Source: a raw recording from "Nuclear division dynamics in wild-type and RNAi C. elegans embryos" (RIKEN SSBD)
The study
A collection of 3D time-lapse recordings of early C. elegans embryos, either wild type or with one gene silenced by RNAi, made to measure nuclear division dynamics.

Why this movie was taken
It is one recording of the collection, an embryo after RNAi of snfc-5 (R07E5.3); wild-type (N2) embryos were filmed in the same format. It was not chosen for what it shows and may be uneventful. Imaging is label-free DIC, so there is no fluorescent marker and grey levels reflect optical relief. The six panels, in reading order, are six focal planes of the same embryo 3.5 µm apart, not six embryos; a nucleus can pass from one panel to the next. Scale is given as 0.158 µm per pixel. There are 180 frames, 40 s apart, from 0 to 119.3 min; time since fertilisation is not recorded. Anterior is not marked. Frames were shrunk and each divided by its median brightness, so overall brightness cannot be compared over time. In this copy 26 frames are missing and appear black. RNAi timing and efficiency are not given.

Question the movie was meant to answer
When and where do nuclei appear and divide in this snfc-5 RNAi embryo over the recording, and does anything differ from wild type?

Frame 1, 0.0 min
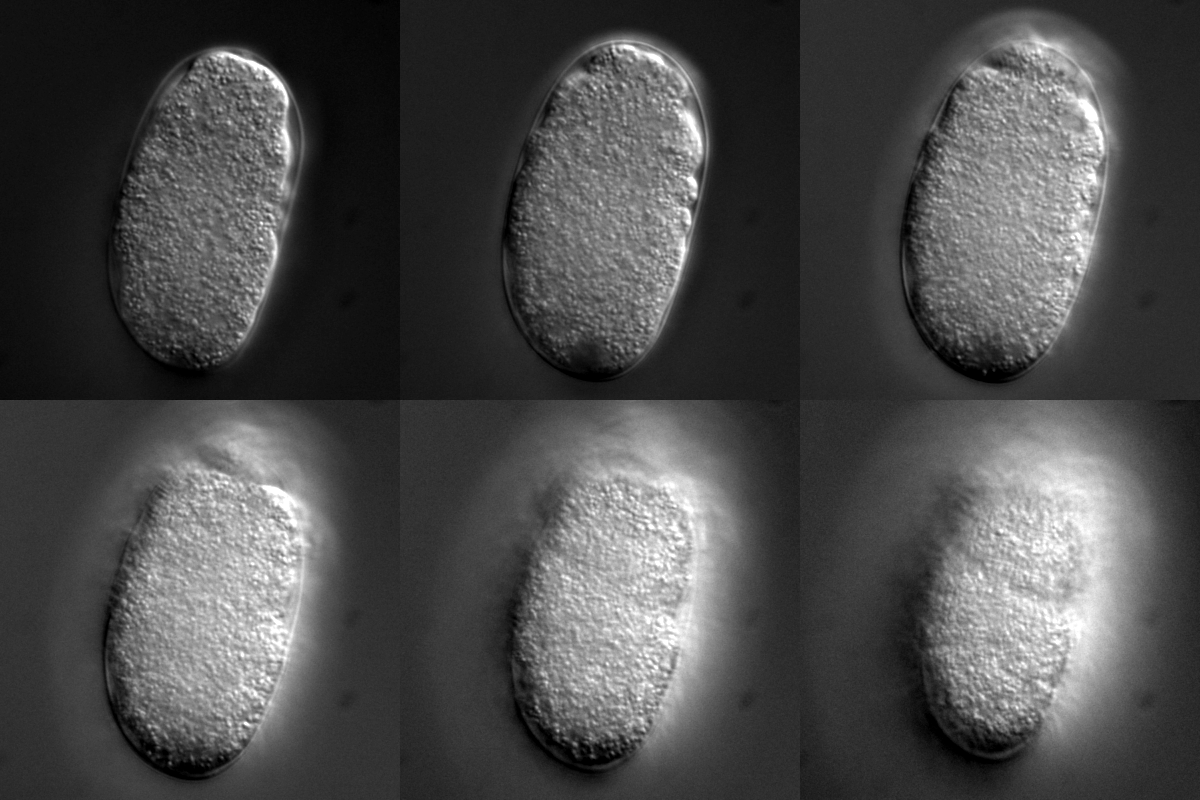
This is a one-cell C. elegans embryo: a single zygote inside a stiff eggshell, its cytoplasm packed with yolk and lipid granules that give the grainy DIC relief. Nuclei exclude these granules, so they should appear as smooth, round clearings. In wild type, the egg finishes meiosis after fertilisation, and oocyte and sperm pronuclei form near opposite ends. Sperm centrosomes then trigger polarisation of the actomyosin cortex, the pronuclei meet, and the spindle shifts posteriorly to give a larger AB and a smaller P1, which later divide asynchronously.

RNAi here targets snfc-5, the worm SNF5/SMARCB1 homologue, a core subunit of the SWI/SNF complex that uses ATP to remodel nucleosomes. Its knockdown is embryonic lethal in other work (PMC9945973), but early cleavages run largely on maternal products, so an effect on their timing or geometry is possible but not assured, especially as knockdown efficiency is unknown.

At this moment the zygote is undivided, with no cleavage furrow. Its surface is scalloped along one flank and pulled away from the shell in places, which suggests cortical actomyosin is already contracting. A dark patch against the cortex at one tip may be the sperm pronucleus; no oocyte pronucleus is clear. Meiosis is therefore probably over and polarisation beginning. The patch would make that tip the posterior, but the frame alone does not establish this.

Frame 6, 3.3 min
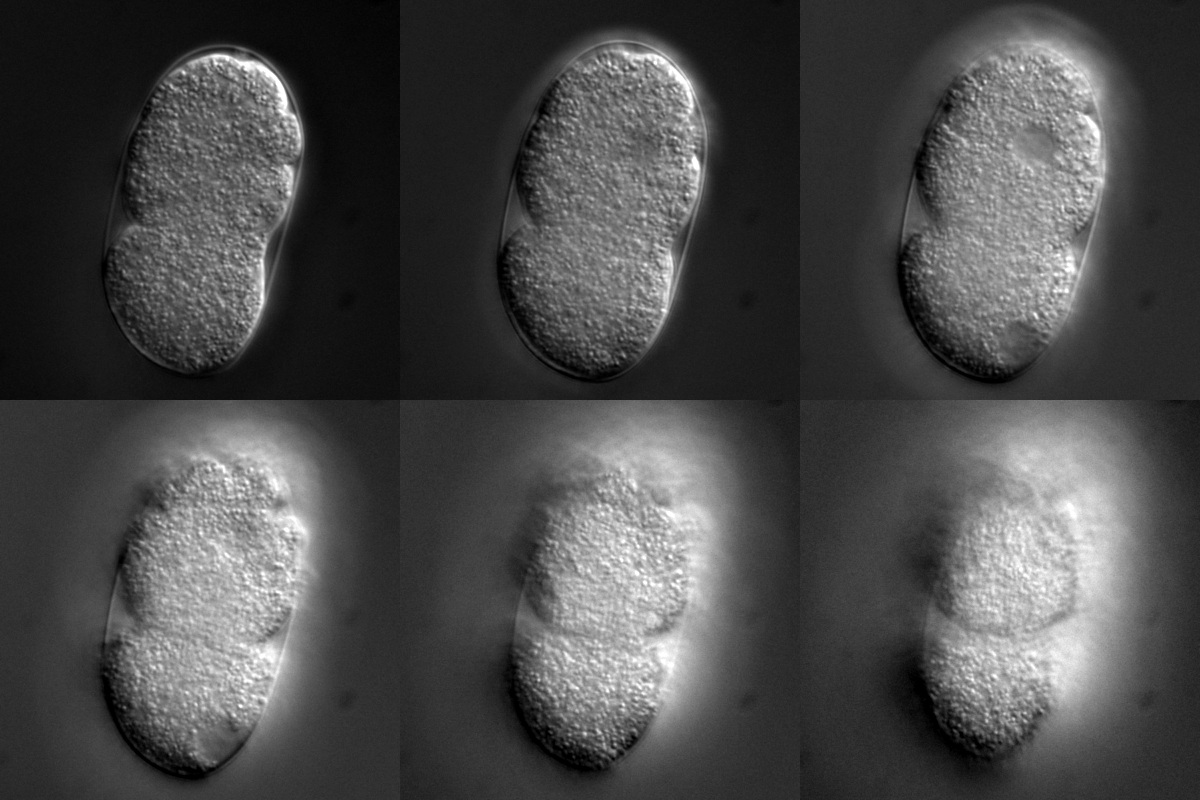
The zygote has polarised and is now in pseudocleavage: its cortex has sorted into a contractile half and a smooth half, with a constriction where they meet. Early indentations came and went at several sites. Between 2.0 and 3.3 min a single furrow deepened from both flanks near mid-length, while the half beyond it rounded up smoothly and the other stayed ruffled. From other work, sperm centrosomes locally lower cortical contractility and actomyosin flows anteriorly, so the smooth half is most likely posterior.

Two pronuclei support this. A granule-free clearing, presumably the sperm pronucleus, lies at the smooth pole and shifts off its tip along the cortex. The other, presumably the oocyte pronucleus, emerges from about 1.3 min beneath the anterior flank and becomes clearer. With no preceding spindle, true cytokinesis is unlikely; the furrow should regress. Nothing yet departs from wild type.

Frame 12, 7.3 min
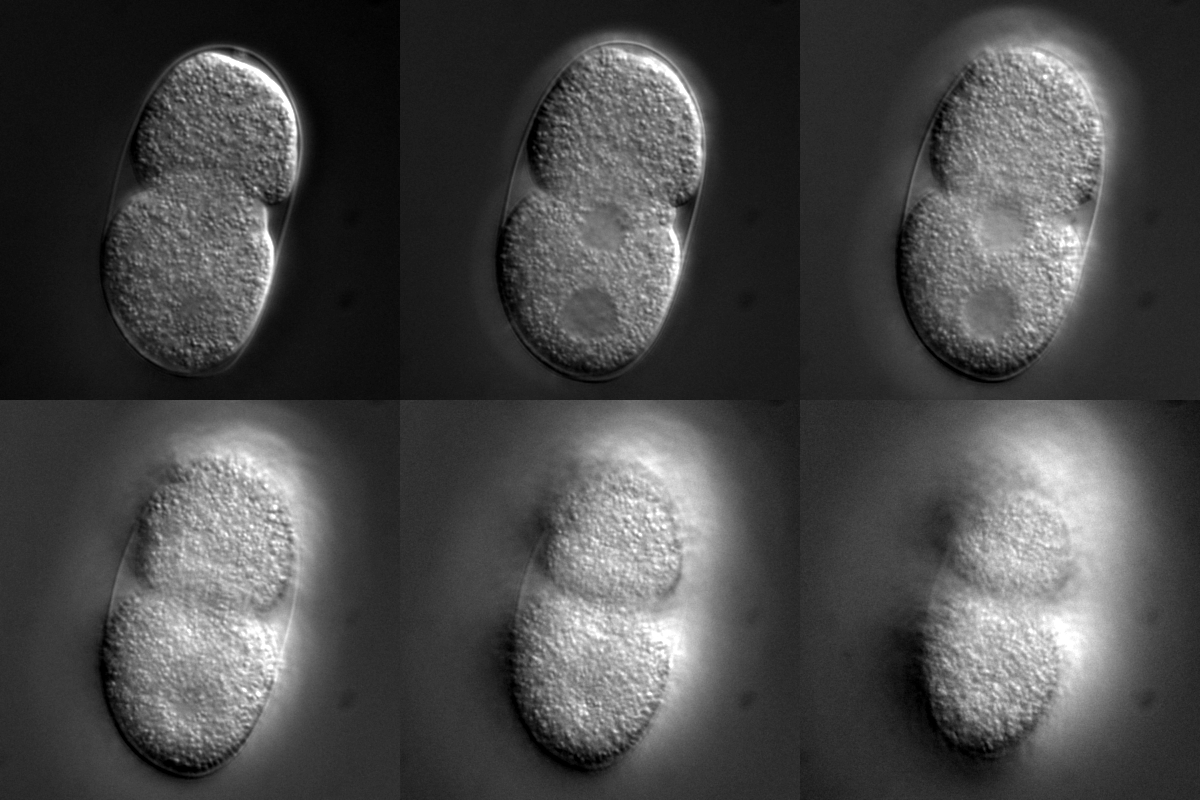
The zygote is bringing its two pronuclei together through the open neck of the pseudocleavage furrow. The oocyte pronucleus creeps posteriorly until about 6.0 min, then by 7.3 min has crossed the constriction into the posterior half. The sperm pronucleus moves less, coming off the cortex toward the cell's interior. In wild type, dynein on the oocyte pronucleus moves it along microtubules from the sperm centrosomes. The speed-up seen here would fit it being captured by that aster, although the microtubules are invisible in DIC.

Both pronuclei also become larger, sharper granule-free clearings, probably because they import nuclear proteins as their chromatin decondenses before mitosis. They have not yet met.

The anterior cortex has lost its ruffles, and the furrow has shifted anteriorly. It remains indented, so regression is not complete, but the pronucleus passing through confirms that this is still one cell. This sequence resembles wild type, with no clear snfc-5 effect so far.

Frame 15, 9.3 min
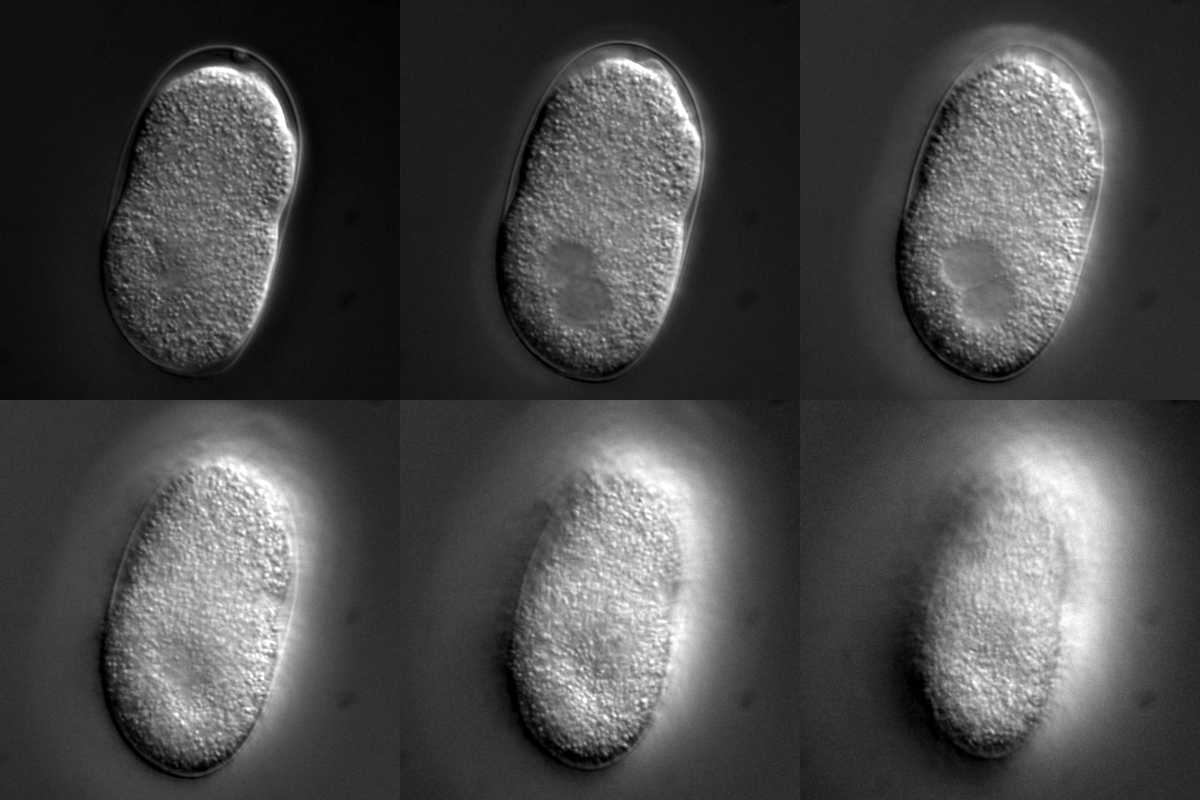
The zygote has brought its pronuclei together and is dismantling its pseudocleavage furrow. The oocyte pronucleus covers the remaining gap between 7.3 and 8.0 min while the sperm pronucleus barely moves, consistent with dynein-driven travel toward the sperm asters. They meet well inside the posterior half, about 70% of the way along the egg as in wild type, and flatten against each other. They remain two separate clearings, since worm pronuclei keep their envelopes until mitosis.

From 8.7 to 9.3 min their shared boundary tilts and the pair edges slightly forward. This is probably the start of centration and rotation: in wild type, centrosomes sit at the ends of that boundary, and microtubule pulling turns them onto the long axis.

The furrow stays deep at 8.0 min, then relaxes to shallow dents by 9.3 min, confirming that it was not cytokinesis. Actomyosin contractility has probably fallen. A small dark body beyond the retracted anterior cortex may be a polar body, which would support the assigned axis. No snfc-5 defect is evident.

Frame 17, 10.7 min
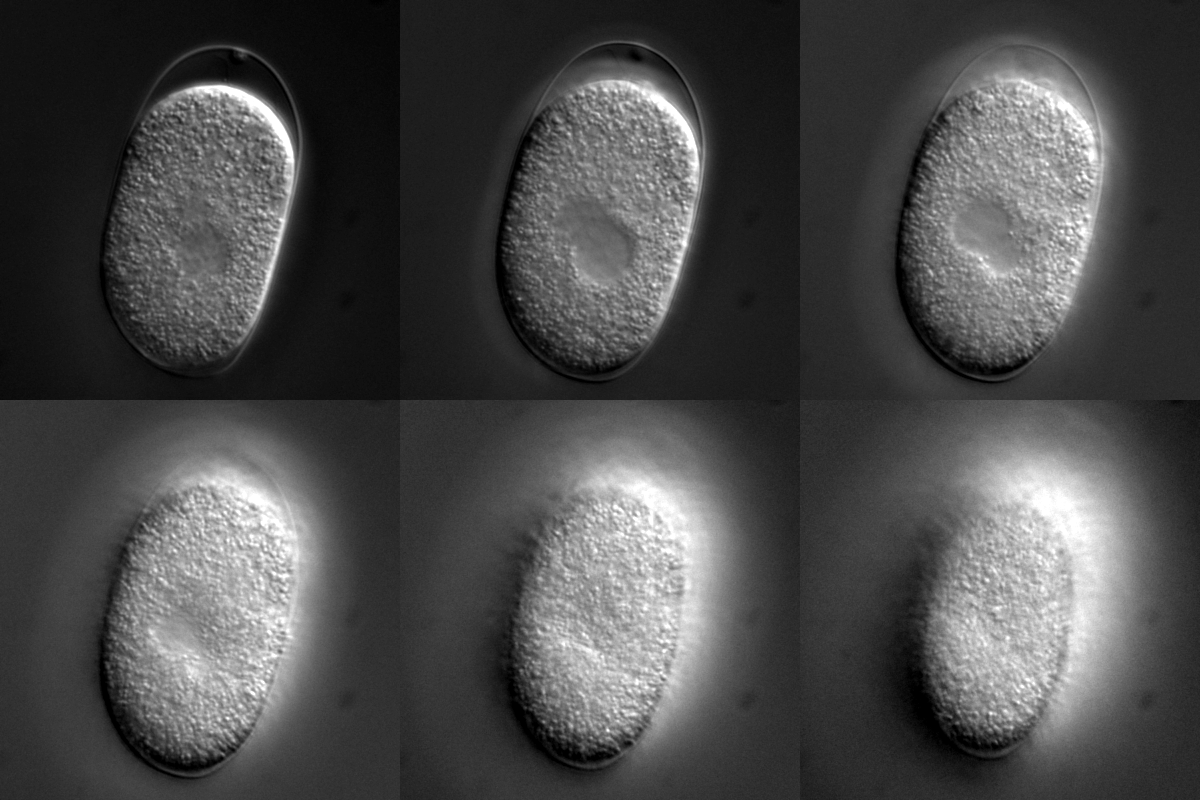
The zygote is moving its joined pronuclei to the cell centre and turning them, the centration and rotation suspected at 9.3 min. Between 9.3 and 10.7 min the pair advances anteriorly by roughly an eighth of the egg's length, to near the middle of the cell. One pronucleus had lain ahead of the other along the long axis; now they sit obliquely, with much of the offset across focal planes, so the rotation is partly in depth. If the unseen centrosomes flank their boundary, this brings the future spindle toward the long axis. In wild type, dynein pulling on microtubules drives both movements. Granules stay excluded, so there is no clear sign of mitotic envelope breakdown.

The pseudocleavage furrow is shallow at 10.0 min and gone by 10.7 min. As the waist fills out, the zygote shortens and its smooth anterior surface retreats from the shell, probably as cortical tension evens out at constant volume. The small body stays beside the shell, consistent with a first polar body. This still resembles wild type.

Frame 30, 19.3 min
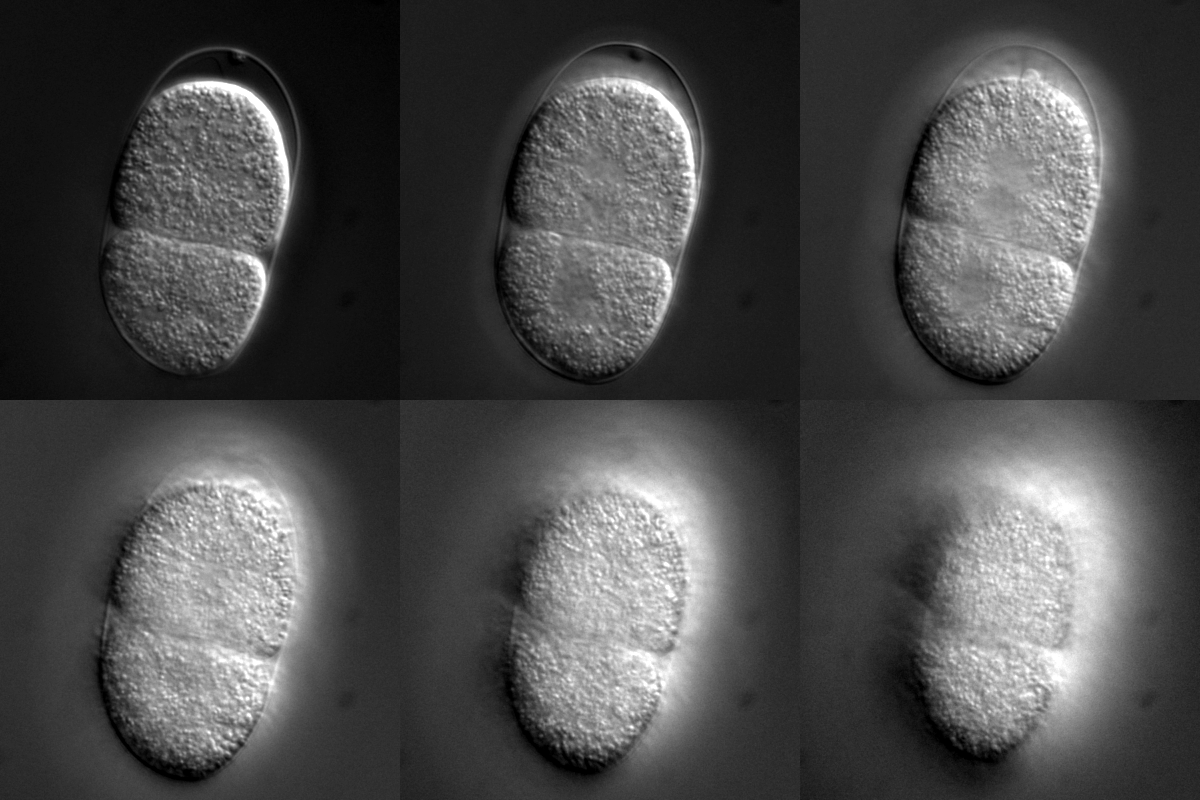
The zygote has completed its first mitosis and divided unequally into AB and P1. The pronuclear edge softens at 12.0 min, and by 12.7 min only a diffuse patch remains near mid-cell, as granules invade what the nuclear envelopes had excluded. Envelope breakdown therefore probably fell between 12.0 and 12.7 min. By 14.0 min the patch is drawn out along the long axis, as expected for the spindle.

Anaphase falls between 14.0 and 16.0 min, which was not recorded. At 16.0 min the cleavage furrow is starting as a notch, deepest on one flank and in the deeper planes, and a clearing, probably the posterior spindle pole, lies close to the posterior cortex. At 17.3 min a membrane already crosses the deeper planes while the shallow ones are still open, so the furrow closes from one side of the cell. The boundary is complete in the well-focused planes by 18.7 min. AB is the longer, anterior cell; in wild type, stronger posterior pulling on spindle microtubules sets this asymmetry. The outcome supports the assigned axis.

At 19.3 min each daughter holds a blurred central clearing, probably a spindle-pole region with a nucleus starting to re-form. A small bump on AB's anterior surface, first seen at 12.0 min, may be the second polar body. Nothing here departs clearly from wild type.

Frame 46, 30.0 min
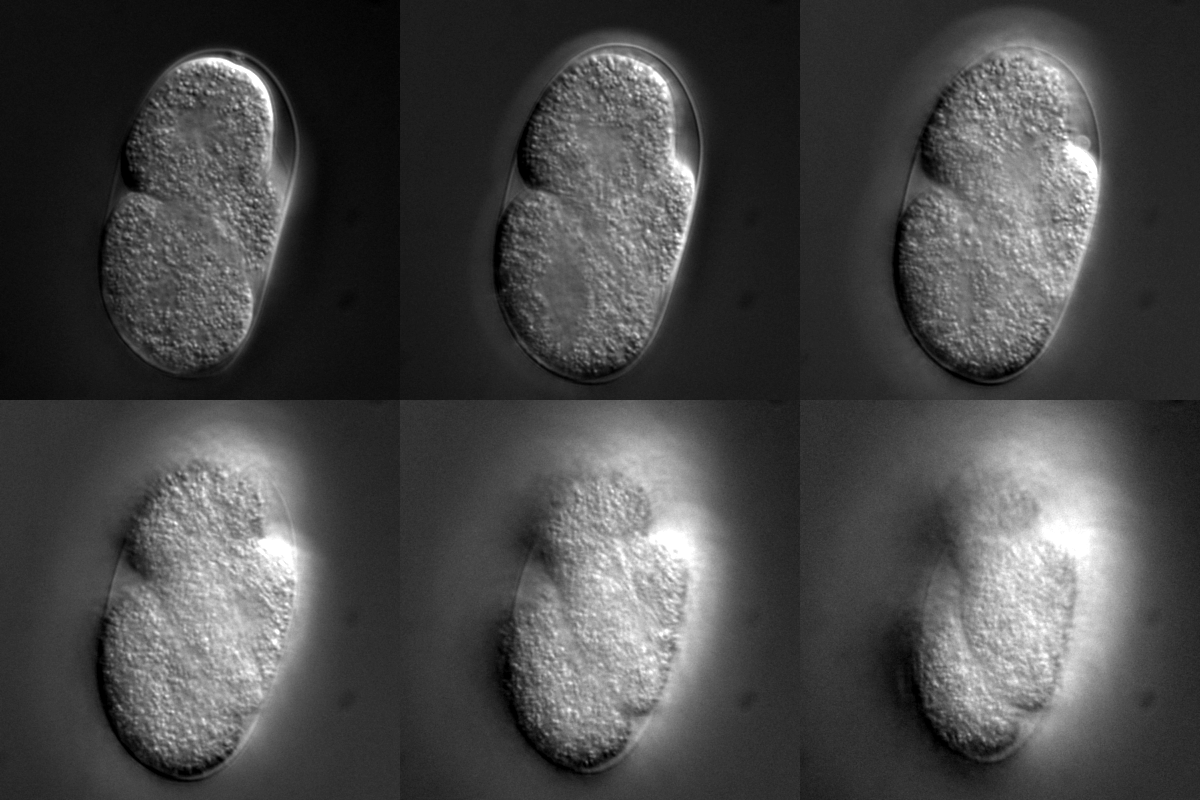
AB has entered mitosis ahead of P1 and is now dividing. By 22.7 min both daughters have rebuilt nuclei, which enlarge through 24.7 min, confirming the blurred clearings at 19.3 min as early re-formation. AB bulges into P1, probably because its cortex is tenser as it rounds. P1's nucleus starts near the posterior cortex and moves inward, consistent with microtubule-driven centration.

AB's nuclear edge softens at 26.7 min and only an irregular patch remains at 28.0 min, when P1's nucleus is still distinct. P1's nucleus is lost by 30.0 min, leaving an elongated clearing along the long axis that may be its spindle. This lag of roughly two minutes resembles wild type, where higher PLK-1 activity and weaker checkpoint delay hasten AB.

By 30.0 min deep notches split AB into an anterior lobe, prospective ABa, and a flank lobe, prospective ABp, which slides posteriorly alongside P1 in the deeper planes. The crowded shell probably skews AB's spindle. Completion of cytokinesis is uncertain; no snfc-5 defect is evident.

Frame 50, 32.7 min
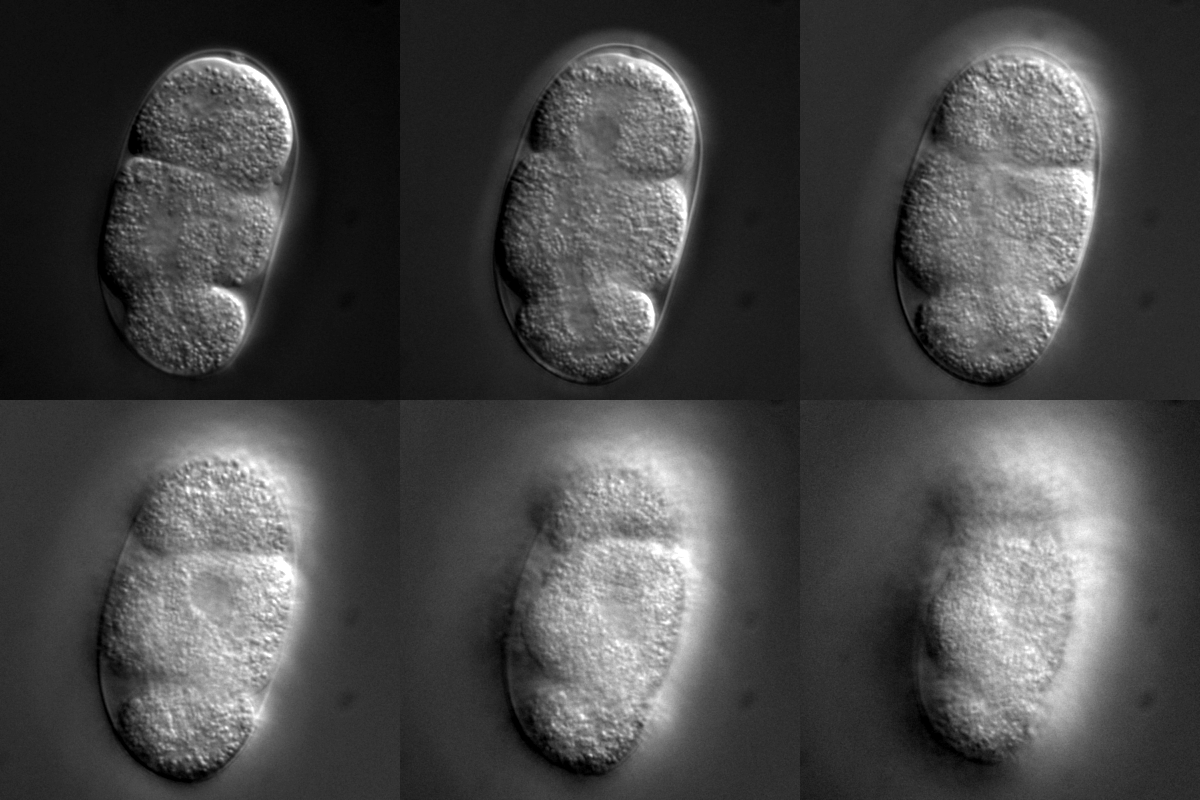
The embryo is reaching its four-cell arrangement: AB has split into ABa and ABp, and P1 is now dividing. AB's notches meet by 31.3 min, forming a continuous boundary, and ABa begins to show a small granule-free clearing. By 32.7 min both daughters have distinct nuclei, ABp's lying deeper, so their envelopes have probably re-formed and begun importing protein. ABa also spreads against the shell as its mitotic rounding probably relaxes.

P1's elongated clearing persists along the long axis through 31.3 min, supporting the earlier spindle interpretation. Its furrow then appears by 32.7 min, between larger prospective EMS and smaller posterior P2. A streaked clearing, probably the spindle midzone, still runs through the neck, so cytokinesis is unfinished. In wild type, PAR polarity makes this division unequal.

ABp's posterior slide brings it both beside EMS and deeper than it, so the dorsoventral axis probably runs obliquely through the focal stack. Division order and geometry still resemble wild type.

